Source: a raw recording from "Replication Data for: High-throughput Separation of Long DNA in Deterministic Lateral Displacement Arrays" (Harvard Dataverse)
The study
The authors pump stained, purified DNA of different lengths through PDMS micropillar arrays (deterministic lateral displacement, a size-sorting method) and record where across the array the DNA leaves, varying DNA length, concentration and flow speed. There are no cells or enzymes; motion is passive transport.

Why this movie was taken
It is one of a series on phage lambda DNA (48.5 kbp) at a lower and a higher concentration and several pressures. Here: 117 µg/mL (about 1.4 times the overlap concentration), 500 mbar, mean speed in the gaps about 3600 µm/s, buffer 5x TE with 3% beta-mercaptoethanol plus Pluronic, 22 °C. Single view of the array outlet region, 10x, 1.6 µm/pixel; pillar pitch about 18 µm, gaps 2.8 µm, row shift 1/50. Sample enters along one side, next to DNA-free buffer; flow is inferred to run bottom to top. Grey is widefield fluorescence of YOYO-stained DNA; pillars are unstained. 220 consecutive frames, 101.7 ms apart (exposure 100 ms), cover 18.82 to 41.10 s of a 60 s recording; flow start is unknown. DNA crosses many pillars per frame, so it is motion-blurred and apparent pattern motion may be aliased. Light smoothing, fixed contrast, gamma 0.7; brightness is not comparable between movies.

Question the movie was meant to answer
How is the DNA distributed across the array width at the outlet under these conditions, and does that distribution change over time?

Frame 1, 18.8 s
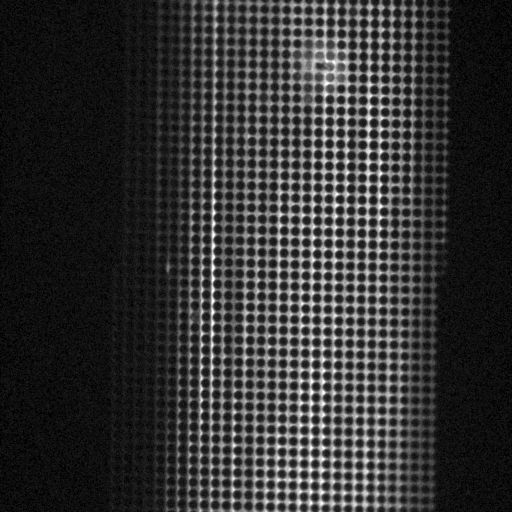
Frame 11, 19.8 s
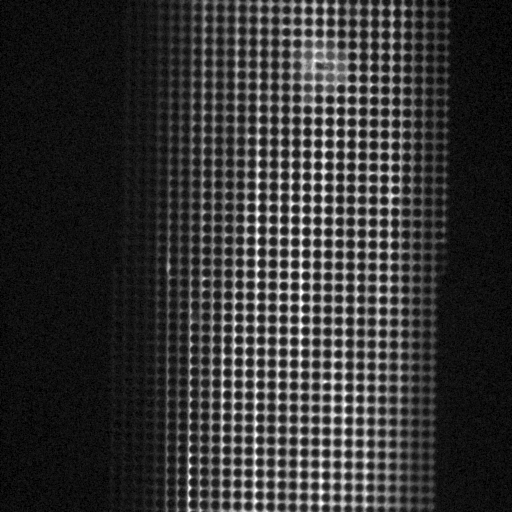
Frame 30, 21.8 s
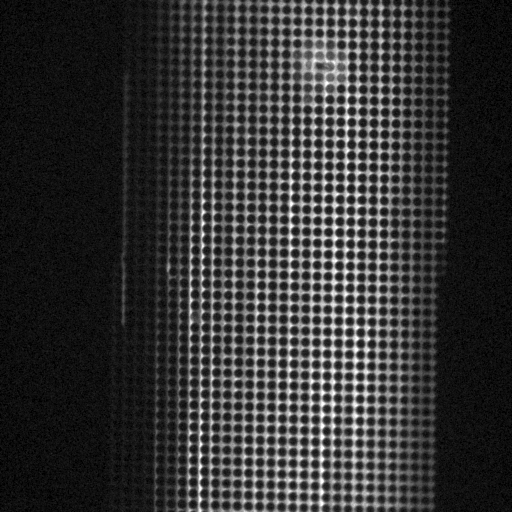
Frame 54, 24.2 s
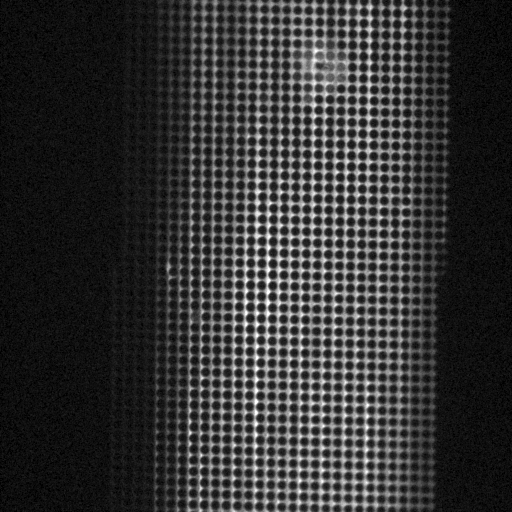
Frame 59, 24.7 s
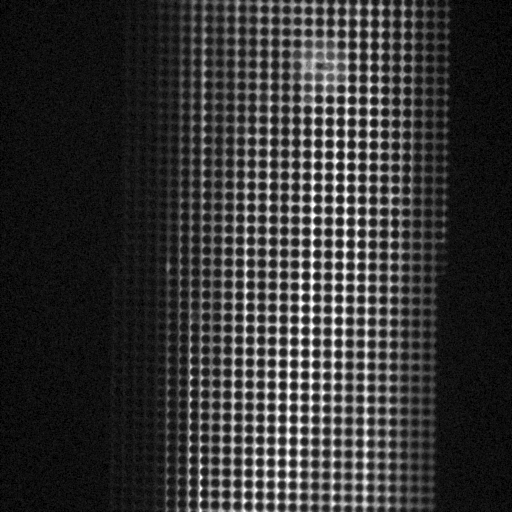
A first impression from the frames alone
The outline and mean position stay fixed while the interior reorganises within tenths of a second. The stream keeps nearly constant edges for 22 s, or about 40 liquid replacements, while lanes appear, split and vanish inside. The earlier measurement gave a width of about 19 columns, varying by one, and a mean position varying by about 0.2 column. Unsteady feeding or a wandering sample-buffer boundary should move the edges too. A fixed envelope with a fluctuating interior looks like lateral redistribution that roughly conserves DNA. Such statistically steady mixing is what an elastic instability of stretched, overlapping chains could produce, and it would set sorting resolution through fluctuation rather than critical size. The behaviour is seen; the mechanism is inference.

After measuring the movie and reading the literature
DNA streaks flicker nearly independently inside a broad stream
In this movie, fast-flowing DNA leaves the sorting array in bright streaks that flicker almost independently of one another and are mostly carried through the view, so the steady outline is what averaging many such streaks would give and is not evidence that DNA is shuffled sideways and conserved.

What the claim would need and lacks comes first: no dye-only stream, inlet view, velocity measurement or dilute low-pressure movie was available, so the cause of the flicker is untested, and each condition is one recording.

Lambda DNA leaving this array does flicker. In the 500 mbar movie each bright column varies by about 7.6%, against 0.4% noise, and loses memory of itself within 0.3 s. The half-maximum width stays at 20.2 columns (sd 0.28). The description is right as far as it goes.

The inference from it fails. Shifting every column's time series independently destroys coordination, yet edges and width are as steady in the surrogates, and the real centroid wanders more (0.135 against 0.108). A steady outline is what averaging some twenty nearly independent columns gives.

The reader's own test agrees. Variance of the total over the sum of column variances is 2.11 [1.63-2.68], and 1.24 [1.06-1.48] in blocks of ten. Synthetic conservation gives zero, independent columns 1.09, and independent columns with 12% crosstalk 1.79. The upper half of the field, three short bands and unlinearised intensities agree. Independence is not exact: columns up to five apart correlate weakly, and a small shared component remains. Whole-stream conservation appears in none of the four flickering movies; a weak hint of sideways exchange appears in one (6 ug/mL, 2000 mbar).

Lanes mostly travel. A column 143 um downstream repeats the signal one frame later (r=0.89), and at 287 um r=0.75, at about 1.5 mm/s. Flicker is equal at bottom and top of the view, so it was present before the view. Some evolution is not excluded, since correlation falls with distance, to 0.62 at 100 mbar.

Flicker is present in 4 of 5 movies and absent in the one at 10 mbar (0.54% against noise 0.44%), which argues against lamp noise and, less strongly, against clumps in the sample. It is present in 2 of 2 dilute movies, below overlap, though only at higher pressure. That weakens a mechanism that needs overlapping chains.

Exposure smears about 150 um and widefield sums over depth, so finer exchange is invisible; exchange far upstream, scrambled before the outlet, is also possible.

The source already reports instabilities above about 1 mm/s for concentrated T4 DNA and attributes them to viscoelasticity; later papers from the group describe lambda DNA waves in pillar arrays. A viscoelastic origin is plausible here, about 65%, but inferred. What is left as new is small: near-independent columns in one movie, and flicker in two dilute lambda movies.

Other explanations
1. Lateral redistribution conserving DNA (first reader). For: elastic flows mix sideways; at 6 ug/mL, 2000 mbar columns 2-3 apart are anticorrelated (-0.13, -0.17, outside the null) and the block-5 ratio is 0.84 [0.68-0.99], although with gamma not undone it is 0.97. That may be the stream edge wobbling. Against, in the main movie: ratio 2.11, no anticorrelation, centroid no steadier than chance. Exchange far upstream, later scrambled by speed differences between columns, is not excluded. 10% for the main movie.

2. Feed or pressure pulses common to all columns. For: the total varies 2.4% against 1.7% in surrogates and travels downstream (r=0.81 at 3 frames); block-10 ratio 1.24; distant correlation at 6 ug/mL, 1000 mbar. Against: main-movie columns six or more apart are uncorrelated, and 7% common mode would give 11. 10% as main cause; a small contribution is likely.

3. Clumps or uneven mixing in the fed sample. For: independent streaks would look alike, and it could serve the dilute movies too. Against: the 10 mbar movie at the same concentration is smooth, but little liquid passes in 22 s at that pressure, and it is one movie. 15%.

4. Lamp, camera or counting noise. Against: 10 mbar total CV 0.1-0.2% and noise CV 0.4%. Under 2%.

5. Optical crosstalk. Could explain much of the neighbour correlation (12% in the control gives 0.32 against 0.22 observed), not the flicker. The actual crosstalk was not measured.

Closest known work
Nearest, PMC9611613 (opened): same device and dataset; time-varying stream and streamwise concentration variation attributed to viscoelasticity. Differs: shown for T4 DNA, no test of column independence. What is left as new is only that test, and flicker in two dilute lambda movies.

PMC10893274 (opened, passages; same group, 2024): lambda DNA at 400 ug/mL in quadratic, hexagonal and disordered arrays; concentration waves and fluctuations, Fourier analysis, and the statement that such waves interfere with DLD sorting. Differs: higher concentration, different arrays.

PMC10603618 (opened, passages; same group, 2023): viscoelastic waves of lambda DNA (400 ug/mL) in triangular-pillar arrays, with Deborah-number thresholds and mixing. Differs: array and concentration; no DLD outlet profiles.

PMC5430809 (abstract only, not opened): elastic turbulence in entangled semi-dilute DNA in a rheometer; no pillar array.

PMC6368571 (abstract only, not opened): elastic waves in dilute polymer flow between two obstacles; elastic turbulence does not need overlap; not DNA sorting.

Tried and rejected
Half-maximum edges as evidence of a special constraint: rejected in the main movie by shift surrogates. In both dilute movies the left edge is slightly LESS steady than surrogates (0.237 against 0.213-0.232; 0.249 against 0.222-0.239); their right edge is the array end and uninformative. Single-column ratio: inflated by crosstalk, so repeated in blocks with synthetic controls. Ten-column blocks in the dilute movies are uninformative, since one block holds nearly all the stream. Ratios at 10 mbar: discarded as noise (0.12 to 1.6 with band and block, negative without gamma correction). The 100 mbar total drifts from 38.8 to 41.4 units; its undetrended ratio is 3.07 and width sd 0.127 against 0.067 in surrogates, so detrended values were used.

Travel: at 71 um in the main movie the best whole-frame lag is 0 with r=0.78, lower than at 143 um; I take this as half-frame sampling. Speed at 6 ug/mL is unreliable because transit is under about one frame.

Processing: 100 ms exposure smears about 150 um of streak at 1.5 mm/s and widefield sums over depth, so shorter or depth-limited exchange is invisible and CVs are lower bounds. The excerpt is the middle 22 s of 60 s. Unlinearised intensities give the same main-movie ratios; the unknown black level was not tested. Raw frames were viewed.

